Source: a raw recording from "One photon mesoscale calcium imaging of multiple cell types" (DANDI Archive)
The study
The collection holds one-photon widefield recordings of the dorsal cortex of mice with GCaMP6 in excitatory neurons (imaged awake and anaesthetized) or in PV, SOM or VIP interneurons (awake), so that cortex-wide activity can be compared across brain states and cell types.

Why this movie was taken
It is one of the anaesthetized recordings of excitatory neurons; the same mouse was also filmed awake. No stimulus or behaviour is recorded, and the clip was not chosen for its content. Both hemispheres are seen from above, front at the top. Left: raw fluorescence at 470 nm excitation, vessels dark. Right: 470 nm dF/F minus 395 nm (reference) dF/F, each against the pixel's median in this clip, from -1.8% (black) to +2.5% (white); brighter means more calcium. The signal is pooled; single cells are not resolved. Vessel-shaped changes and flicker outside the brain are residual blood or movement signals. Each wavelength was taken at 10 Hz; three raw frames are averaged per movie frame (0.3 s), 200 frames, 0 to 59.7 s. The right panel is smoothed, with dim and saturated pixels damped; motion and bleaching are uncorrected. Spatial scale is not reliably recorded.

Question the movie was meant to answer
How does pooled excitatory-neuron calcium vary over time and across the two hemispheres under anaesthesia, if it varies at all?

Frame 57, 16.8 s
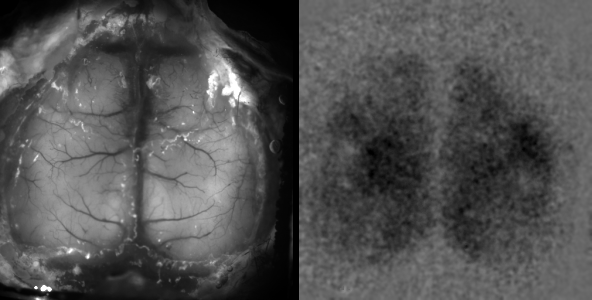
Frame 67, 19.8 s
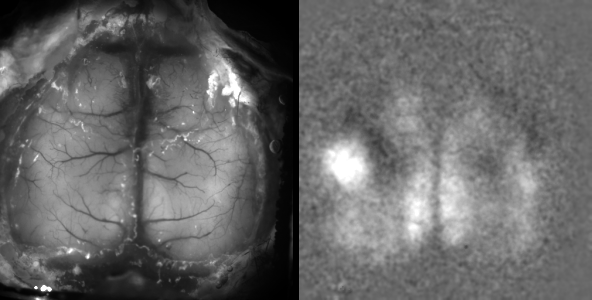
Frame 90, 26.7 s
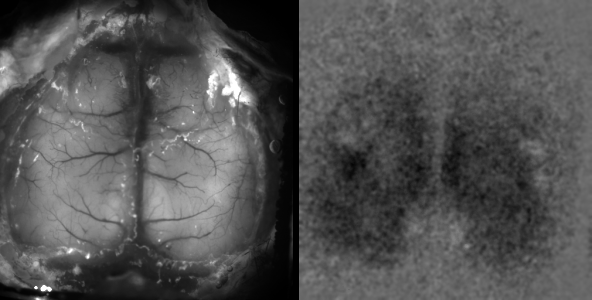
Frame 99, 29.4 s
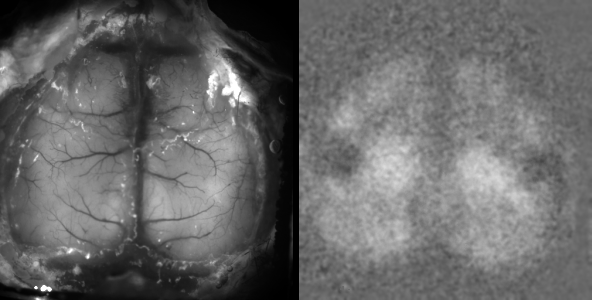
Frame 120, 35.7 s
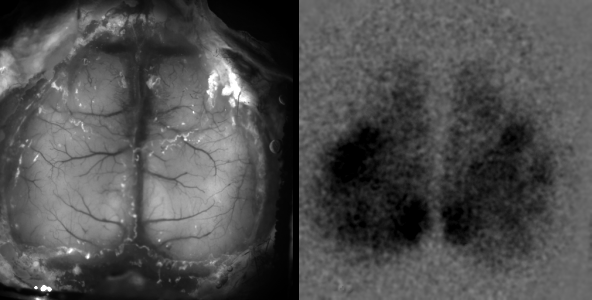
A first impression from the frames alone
Retrosplenial and anterolateral populations switch between firing together and firing in opposition. At 15.3 s the strips and the anterolateral arcs are both strongly active around quiet lateral/central cortex. At 40.8 s the same kind of arcs are intense while the strips are low. At 30.6 and 51.0 s the strips fire with lateral cortex deeply low. At 37.5 s the strips are very low while a left central/anterolateral focus fires, and at 54.0 s nearly all fire together. Established knowledge: retrosplenial cortex belongs to a midline network often distinct from lateral sensorimotor networks. Inference: the sign of the coupling is not fixed, so there may be several discrete network modes rather than one slow wave or simple mutual suppression.

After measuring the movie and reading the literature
Midline cortex semi-independent; switching of coupling not shown
In one minute from one anaesthetised mouse, the back-midline cortex and the front-side cortex sometimes brighten together and sometimes oppositely, about as often as two weakly coupled areas with unchanging coupling would, although whole-cortex patterns show a slight, borderline tendency to recur in groups.

Two limits come first. Whole-cortex frames in this movie cluster slightly more than stationary surrogates (family-wise p = 0.02-0.06 over four versions), so weak recurring patterns are not excluded. And each frame averages 0.3 s, so fast waves could be collapsed into one picture; that test cannot be run here.

What the first reader saw is real. Midline strips, probably retrosplenial cortex, and mirrored frontal-to-lateral arcs appear in different combinations within a minute, in 5 of 6 cited frames; at 37.5 s the arcs are hardly raised. Signals are 15-19 times the noise outside the brain, match across hemispheres (r = 0.96, 0.89), and keep their signs in the unsubtracted 470 nm panel, so neither the subtraction nor display made them. The per-pixel median sets what counts as 'low', but not the correlations. One minute was excerpted from a longer run.

The claim that the sign of coupling switches is not supported. Over the minute the areas are weakly, positively correlated (r = 0.25, lag 0). Such signals must sometimes oppose: 27 of 200 frames do, against 26 expected from surrogates with fixed coupling (p = 0.46), mostly for single frames. None of 40 overlapping sliding-correlation tests in this movie reached p<0.05. Strong planted switching was nearly always found at the shortest window, but weaker switching every 2 s was missed half the time.

The reader is right that one global wave or mutual suppression is not enough: a global component carries 63% of variance and an arc-against-strip component 10%, and no fixed lag predicts one area from the other. I put a shared fluctuation plus partly independent local events at about 70%. Area identity, anaesthetic depth and cellular cause are untested.

Results against this reading: both-low frames are slightly many (25, surrogate 95% limit 23-25); sliding r reached lower at 6.3 s than surrogates usually do; and both other anaesthetised mice show excess variation at short windows, unlike the awake clip. One of those mice has bistable midline activity, the other vessel and motion signals, so this is only a lead.

The record has no paper. The nearest work I opened, PMC11116703, already reports separate, prominent retrosplenial components under isoflurane; PMC10764905 reports a largely disjoint retrosplenial calcium network, and PMC5401891 recurring motifs. Only the negative switching test for this clip is left as new.

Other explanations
1. Several recurring network patterns, with coupling differing between them (about 20%). For: borderline clustering excess here (family-wise p 0.02-0.06); excess sliding-correlation variance in SLC07 and SLC02. Against: 0 of 40 window tests here; opposed frames at the surrogate count; opposed runs mostly one 0.3 s frame; clusters are mostly the global level at different intensities plus arc-type and strip-type maps.
2. One fixed lag (<5%). Against: peak at lag 0; cross-validated R2 for RSC from arcs -0.06 (lag 0) and -0.19 (+/-5 lags).
3. One travelling wave sampled at different phases (about 5% as the whole cause). For: weak phase preference, R = 0.27 (shift null 95% 0.23). Against: all phase differences occur; peak-triggered maps (20 events each) show no consistent strip-arc sequence. The decisive test needs faster imaging and cannot be run: each frame averages 0.3 s and 21% of RSC power lies above 1.3 Hz, near the 1.67 Hz limit.
4. Simple mutual suppression (<3%). Against: correlation is positive; -0.35 to -0.46 appears only after global regression, which pushes values negative.
5. Blood, subtraction or motion (<3%). Against: bilateral, non-vascular, same signs in raw 470 nm. The 395 nm channel alone was not available.
6. For the other mice: SLC07 midline activity is bistable (2nd percentile -3.65%), SLC02 shows vessel and edge-motion signals; either might give the excess, neither is proven.

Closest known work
Nearest: PMC11116703 (opened passages), group ICA of widefield RCaMP imaging in 3 mice from deep isoflurane to awake. Same: bilateral retrosplenial components separate from somatosensory and motor ones, most prevalent in deep anaesthesia, mutual r 0.80 deep and 0.38 awake; a balanced mix of components in lighter anaesthesia. Its Fig 1A caption describes 0.25 s frame sequences by state and may show such frames. Differs: no sliding-correlation or sign test against anterolateral cortex in the passages read. What is left as new is only that test, negative here.
PMC10764905 (opened passages): under light isoflurane, excitatory-neuron calcium gives a retrosplenial-centred network among the least overlapping. Differs: static networks.
PMC5401891 (opened passages): voltage slow waves under anaesthesia fall into motifs, one from somatosensory to visual/retrosplenial. Differs: only events over 50% of cortex.
PMC7096182 (opened passages): retrosplenial cortex most strongly modulated around hippocampal ripples under urethane/sleep; a possible driver, untestable here.
PMC5328594 (opened passages): GCaMP motifs in anaesthetised and awake mice; cites Mohajerani 2013, 'Spontaneous cortical activity alternates between motifs defined by regional axonal projections', which I could not open, title only.
PMC8055070 (opened passages): interacting delta voltage waves; no retrosplenial sign result in passages returned.

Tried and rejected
Sliding correlation with fixed-coupling surrogates: 0 of 40 window tests below 0.05 in the main movie. Half-to-half change in r: p = 0.14. Fixed lag and lagged regression: no prediction. Phase locking: weak but just above its null. Quadrant and opposed counts against surrogates: near expectation except slightly many both-low frames. K-means: in the first run 5 of 12 nominal tests were at or below 0.05; the corrected rerun is borderline, so this was not rejected; no planted control was run for it, and it was not rerun in the other movies. Global-regressed anticorrelation: rejected as evidence of suppression. Surrogate excess was found in SLC07 (p from <0.002 to 0.06) and SLC02 (0.002-0.03 at 2.1-3.3 s; unfiltered 0.16-0.71 at longer windows). VIP and SOM clips not opened (different cell types). The last search was refused as none were left.

